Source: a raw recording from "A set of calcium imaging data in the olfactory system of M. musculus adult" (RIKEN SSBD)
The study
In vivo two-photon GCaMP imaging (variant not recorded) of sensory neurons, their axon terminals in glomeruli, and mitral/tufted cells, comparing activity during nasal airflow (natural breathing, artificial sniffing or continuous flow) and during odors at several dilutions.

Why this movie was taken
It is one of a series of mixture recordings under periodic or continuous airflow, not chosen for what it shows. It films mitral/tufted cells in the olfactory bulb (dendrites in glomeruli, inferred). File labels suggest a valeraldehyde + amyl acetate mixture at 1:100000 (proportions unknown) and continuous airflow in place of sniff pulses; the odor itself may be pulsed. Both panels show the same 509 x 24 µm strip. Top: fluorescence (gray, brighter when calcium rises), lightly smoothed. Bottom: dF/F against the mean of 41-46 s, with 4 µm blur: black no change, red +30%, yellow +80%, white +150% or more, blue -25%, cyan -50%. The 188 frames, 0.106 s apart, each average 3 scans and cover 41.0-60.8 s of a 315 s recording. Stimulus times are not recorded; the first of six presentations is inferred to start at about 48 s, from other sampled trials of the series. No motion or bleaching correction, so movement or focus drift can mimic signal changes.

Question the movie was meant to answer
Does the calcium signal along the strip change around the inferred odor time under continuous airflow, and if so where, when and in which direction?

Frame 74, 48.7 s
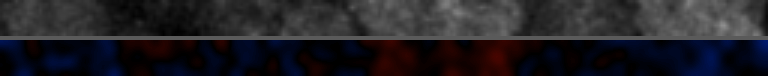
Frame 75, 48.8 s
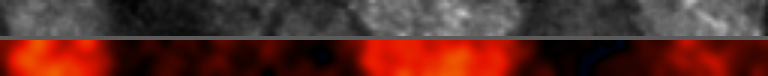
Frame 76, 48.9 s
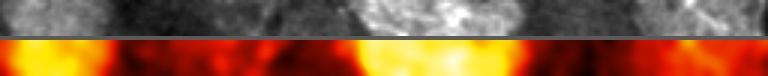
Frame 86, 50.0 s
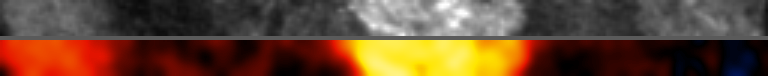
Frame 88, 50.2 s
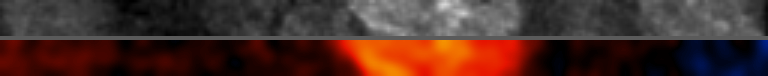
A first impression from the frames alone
The odor response has two peaks about 0.6 s apart under airflow labelled continuous. Seen: calcium rises in three domains in the same 0.1 s step at 48.8 s, peaks near 49.0-49.2 s, falls to a trough near 49.4 s, peaks again near 49.7 s and then decays in place. My notes record the same double peak in another continuous-flow recording of this strip. Inference: sensory drive arrived twice, probably because the odor was pulsed at the sniff interval although the carrier flow was steady. If delivery was in fact steady, a circuit source becomes likely, such as feedback inhibition with rebound or synchronous bursting of sister tufts. The label alone therefore cannot be used to call this response sniff-free.

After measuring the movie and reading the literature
Two-peaked odor response probably reflects two odor pulses
In two mouse smell-center recordings labelled as steady airflow, the first odor response had two peaks about 0.6 seconds apart, as it did with artificial sniffs, so the odor itself was probably delivered in two pulses, though no record of delivery exists to prove it.

The cause cannot be tested here: there is no odor or valve trace, steady-odor control or sensory-terminal movie, and only the first of six presentations is in each file.

What is seen: the strip responds to the first odor presentation with two peaks. Pooled over five domains, the rise after the trough exceeds every one of 137 quiet windows in 4 of 4 movies, two labelled continuous and two periodic. In the main movie peaks are near 49.0-49.1 and 49.7 s with a trough near 49.4 s. Domain by domain the claim must be narrower. Only end and leaf pass alone in the main movie, and 11 of 20 domain-movie pairs overall; the small domain has a shoulder in the main movie, and leaf has no clear rebound in movie 9. So 'all responding domains' is not supported. Motion and duplicate frames do not explain the dip, and it survives in the large domain when clipped pixels are removed. Averaging three scans cannot create a trough between peaks five to six frames apart.

The informative comparison is with the sister movies. Fitted spacing averages 0.606 and 0.617 s under continuous flow and 0.602 and 0.597 s under periodic flow. In both periodic movies the baseline oscillates with a 0.60 s period and odor peaks keep a similar phase to it; in both continuous movies no comparable rhythm is present before or after odor. The label therefore appears right outside the odor window, yet the response carries the sniff interval. The simplest reading is two odor pulses on a steady carrier, an inference I put at about 80%.

Evidence against it: a smooth adapting response fits better than two pulses in 3 of 10 continuous domain-movie pairs, including the large domain in both movies. It also wins for that domain in one periodic movie, so the fit does not discriminate there. A weak component near 1.5 Hz appears in leaf and far of the main movie. Flow disturbance during odor (about 9%) and circuit rebound (about 7%) remain open.

The source paper could not be opened; the record warns that odor may be pulsed. The nearest opened paper, PMC9145232, already shows mitral/tufted cells following odor pulses in constant flow, and PMC3027679 reports no slow rhythm under continuous flow in rat. If pulses are the cause, nothing is left as new biology. The practical lesson is that 'continuous' in this file name should not be read as one steady odor step.

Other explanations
R1, flow pulsed together with odor during the odor window, or disturbed by the valve: about 9%. For: gives the same timing, and flow during odor is not seen. Against: no comparable flow rhythm before or after odor in 2 of 2 continuous movies.
R2, circuit rebound or feedback inhibition under steady odor: about 7%. For: a trough and rise is the expected form; spacing alone cannot exclude an entrained interval, and small and leaf do not rebound in every trial. Against: the interval equals the machine's sniff period and is similar in domains of very different amplitude. Untested: no sensory-terminal or steady-odor movie.
R3, the animal's own breathing or an internal rhythm: about 3%. For: the weak 1.5 Hz component in leaf and far of the main movie. Against: it is not consistent over domains or movie 9.
R4, motion, focus, clipping or processing artefact: under 1%.

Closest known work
Nearest: PMC9145232 (Dasgupta 2022; passages opened): valve-shaped 2 and 20 Hz odor pulses in a flow held constant during stimulation; 29 of 70 cell-odor pairs couple at 2 Hz, and a continuous odor gives less coupling. Same: M/T output follows odor pulses without flow pulses. Differs: electrophysiology, natural breathing, known pulses. What is left as new if pulses caused this: nothing in biology, only a caution about this dataset's label.
PMC8127944 (passages opened): M/T GCaMP6f signals in glomeruli follow odor-plume fluctuations. Differs: awake head-fixed mice, wide field.
PMC3027679 (passages opened): under continuous clean nasal flow in rat no slow bulb LFP rhythm was seen. Same as the flat baseline here; differs: rat LFP, no odor-pulse test in the passages read.
PMC6597857 (passages opened): two-photon GCaMP, artificial inhalation at 0.25 Hz, inhalation-linked responses. Differs: odor arrives with flow.
PMC7378796 (passages opened): respiration-locking of sensory and M/T calcium signals.

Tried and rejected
Movement or focus: sub-pixel shifts like baseline. Repeated frames: none. Clipping: double peak remains in unclipped pixels. Processing: 3-scan averaging (0.106 s), light smoothing and 8-bit contrast act on much shorter times or on amplitude only and could not make a dip five to six frames wide between peaks; the excerpt limits the claim to the first presentation. Residual flow rhythm in continuous movies: no consistent one, while the same test finds it in both periodic movies. Single boxcar: worse in 20 of 20 pairs. Steady odor with adaptation: worse in 16 of 20, better in 4 of 20, so not decisive; this compares rms without a parameter penalty. Third pulse at +1.2 s: small bumps in movie 9, not claimed. My first report said clear double peaks by domain too broadly; corrected here.

